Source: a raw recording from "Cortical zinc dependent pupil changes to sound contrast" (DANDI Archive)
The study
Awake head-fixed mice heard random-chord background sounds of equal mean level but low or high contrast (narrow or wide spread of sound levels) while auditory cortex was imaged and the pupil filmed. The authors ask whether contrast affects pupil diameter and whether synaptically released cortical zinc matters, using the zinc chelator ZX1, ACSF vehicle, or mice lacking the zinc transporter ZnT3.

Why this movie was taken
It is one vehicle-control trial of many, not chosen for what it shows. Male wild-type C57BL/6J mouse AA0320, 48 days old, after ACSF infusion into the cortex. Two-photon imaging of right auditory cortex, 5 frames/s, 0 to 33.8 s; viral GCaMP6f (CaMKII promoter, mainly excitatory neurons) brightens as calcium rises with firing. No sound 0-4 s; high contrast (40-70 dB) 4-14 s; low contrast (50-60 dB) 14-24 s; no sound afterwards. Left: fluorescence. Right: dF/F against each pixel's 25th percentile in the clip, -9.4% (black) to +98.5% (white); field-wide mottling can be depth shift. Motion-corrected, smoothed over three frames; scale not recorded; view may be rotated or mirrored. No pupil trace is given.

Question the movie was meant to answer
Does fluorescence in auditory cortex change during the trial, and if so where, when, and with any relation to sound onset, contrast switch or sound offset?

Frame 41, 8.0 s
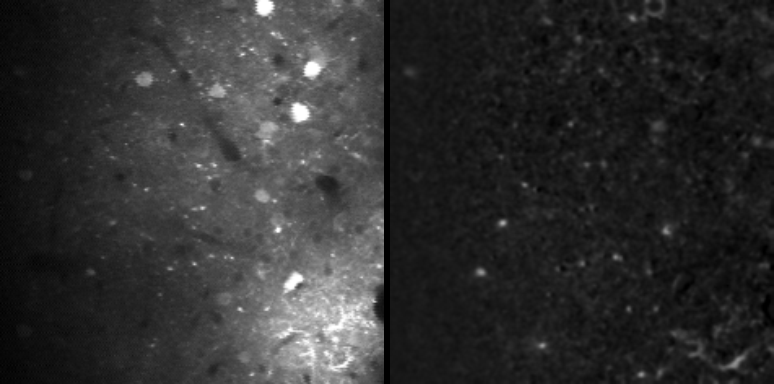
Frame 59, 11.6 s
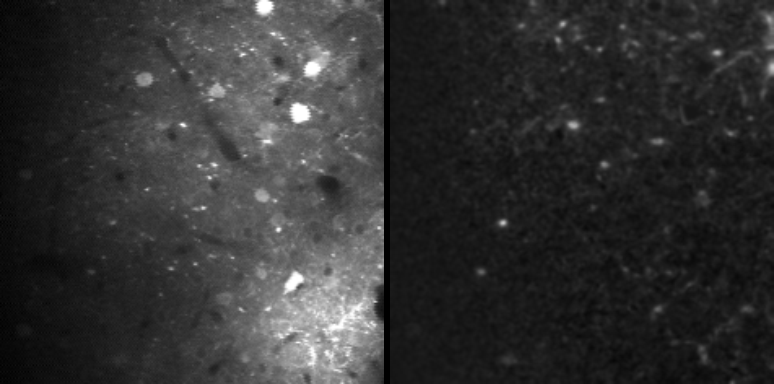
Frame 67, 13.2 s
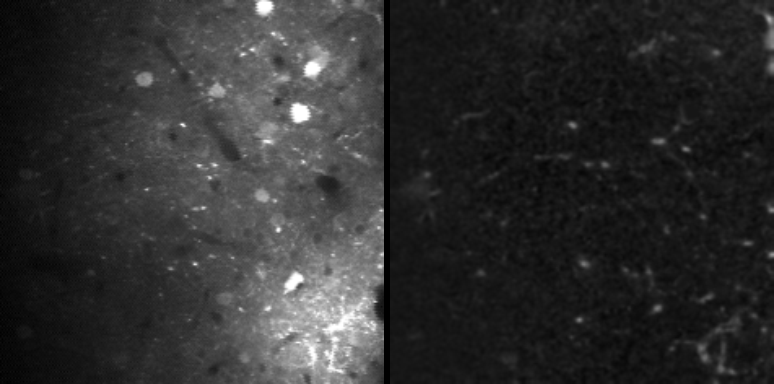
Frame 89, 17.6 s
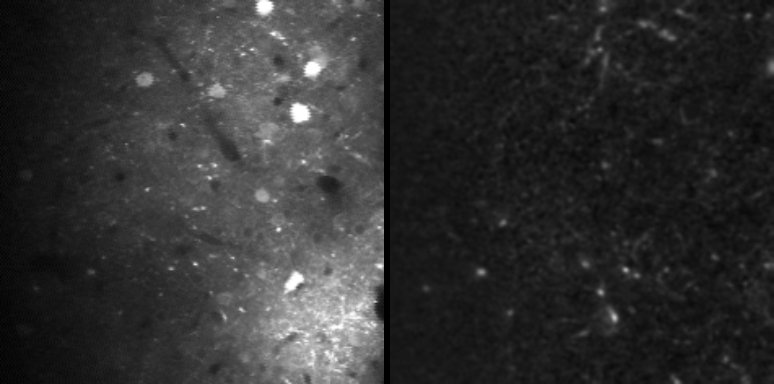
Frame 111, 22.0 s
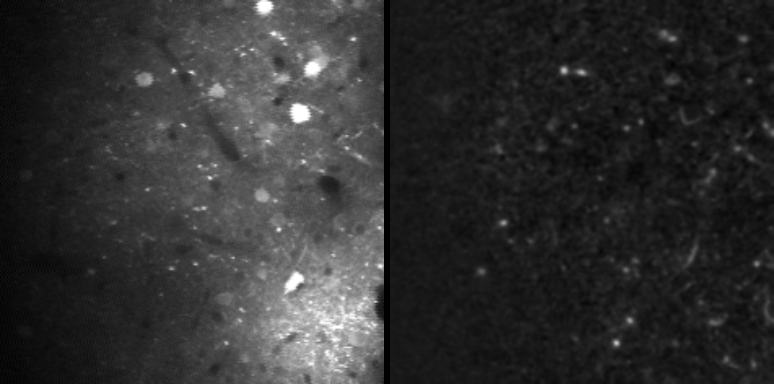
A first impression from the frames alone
Two bouton-like spots stay raised through much of the sound and are absent in both silences. Seen: one spot appears soon after onset (by 4.8 s) and recurs at the same place in most sheets until about 22.6 s. A second, below it, is faint at 6.6 s, clear by 7.6 s and recurs until about 22.2 s, with a weak trace near 24.0 s. Neither is evident at 0-4 s or after about 25 s. The notes treated them as transient elements taking turns and did not report this persistence. They lie where movement mottling is weak. Inference: they could be axonal boutons, perhaps of one axon, driven tonically by sound whatever its contrast, while somata in the plane show no such step. Against this, the plane shifted at 4.0 s and again around 24-25 s, so the spots may simply have been in focus between those shifts. The second spot also starts about 2-3 s late.

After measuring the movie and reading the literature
Two tiny spots glow mostly while sound plays
In one trial in one mouse, two tiny spots in the hearing cortex, out of 79 strongly changing spots, brightened when sound began, stayed bright but fluctuating for most of 20 seconds of sound, and faded over the next few seconds; whether the sound itself caused this is untested.

What could not be tested comes first: there is one trial of this mouse, with no repeat, no reversed contrast order and no movement or pupil trace. Cause is therefore inferred. Two further claims came out against: that the spots are boutons of one axon, and that a rise at the contrast switch is general.

The observation itself is real. Two small spots in the dim left half of the field are dark for four silent seconds, brighten when random chords begin, stay raised but fluctuating for most of twenty seconds, and fade afterwards. They are the best two of 79 strong spots at following the sound, and no circular shift of the sound window gives so good a pair. The upper spot rises at onset, the lower ramps over about three seconds. Both sag before 14 s and rise after it. The end is soft: the upper falls from 22.6 s, the lower lasts to about 28 s.

Focus is the obvious objection, because the brain shifted at 4 s. It fails. Silent frames before and after the sound that match sound frames in local texture as well as sound frames match each other still show A near 0 and B near 40, against 121-192 and 114-159 in sound. Whole-field matching agrees, and 64 neighbouring puncta have no comparable step. Smoothing, display scale and baseline choice cannot produce a 20 s elevation in the left panel.

The link to sound is weaker. A looser count of sound-like spots is at chance here (11 against 11.2) and pooled over six movies (10 against 8.4). Of 242 strong spots, 28 have a top-two rise near 4 s and 23 near 14 s, against 19.6 at any time, not exceptional. One clear analogue occurs in each of 2 of 5 other mice; three have weak cases or none. Chance, arousal and sound-evoked movement, which is documented, remain open.

As to what they are, A and B hardly covary (r 0.13). B has correlated short arms that few control positions show (0.3% of 300), pointing to a soma cap or dendrite rather than a bouton; A stays undetermined.

The source paper could not be opened; the record is silent on this. The nearest paper opened by timescale reports sound information in activity during 30 s tones (PMC4978722). What is left is two small elements in one trial: a new case of a known kind, with modest interest.

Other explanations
1) Focus or lateral shift as whole cause, about 5%. For: real shift at 4 s (0.75 px overall, 1.5 px locally), texture correlation down to 0.80 near 5 s, texture components alone explain 69-73% of spot variance (they also carry time). Against: matched frames before and after the sound, local and global. It may still shape A at 4-7 s.
2) Arousal or movement evoked by sound, about 20%. For: shift at 4 s; subtle sound-evoked movements are documented (PMC13326863). Against: texture change at 14 s is near the median (0.02-0.03). No motion or pupil trace, so untested.
3) Chance timing of spontaneous activity, about 25%. For: loose count at chance, pooled count at chance, no excess of rises at 4 s (28 of 242, 19.6 expected, 14% of times do as well) or at 14 s (28% do as well), gradual offset, selection by eye. Against: none of 141 circular shifts gives as good a best or second-best spot in this movie.
4) Two boutons of one axon, about 5%: see weak A-B correlation and B's arms.
5) Contrast-independent tonic drive: cannot be decided. Block means A 195 high, 138 low; B 146 high, 170 low.

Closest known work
Nearest by timescale, PMC4978722 (passages opened): activity during 30 s tones in rat auditory cortex carries sound information after onset responses adapt. Same: cortex active through tens of seconds of sound. Differs: isoflurane, electrode array, tones, no cellular resolution.
PMC11006897 (passages): auditory cortex axonal boutons in V1, two-photon, 1 s noise bursts; differs in long-range axons, short sounds, repeats.
PMC5614559 (passages): thalamocortical boutons in auditory cortex, short tones, anaesthetised.
PMC10412650 (passages): adaptation after contrast switches in random chords, mouse auditory cortex; transients around silence-to-sound and contrast transitions were excluded from model fits; spikes, 3 s blocks.
PMC6230796 (passages): contrast gain control, extracellular.
PMC13326863 (passages): sound-evoked movement, supports rival 2.
What is left as new: only that two small two-photon elements, not somata in full view, show such a course in one trial of 20 s random chords.

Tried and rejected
Focus or shift as sole cause: rejected by whole-field matching and local matching, before and after sound. An earlier, cruder local match without shift correction was poorer (r 0.90 for A, 0.82 for B; for B 0.18 silent vs 0.45 sound), same direction. Saturation (maxima 136 and 83 of 255) and duplicated frames: rejected. One shared axon: not supported. Population excess of box-like spots: not found. Population excess of rises at 4 or 14 s: not found.
Processing: the clip is one whole trial, not an excerpt or a trial average. 1-2-1 smoothing blurs edges by about one frame and cannot make a 20 s elevation. The 25th-percentile baseline and fixed display scale affect only the right panel; the traces come from the left panel. The single imaging plane is the real risk, addressed by frame matching. Traces are from 8-bit gamma-encoded images, not raw counts.
Two scripts failed because a trace file overwrote the frame stack; rerun from PNGs.

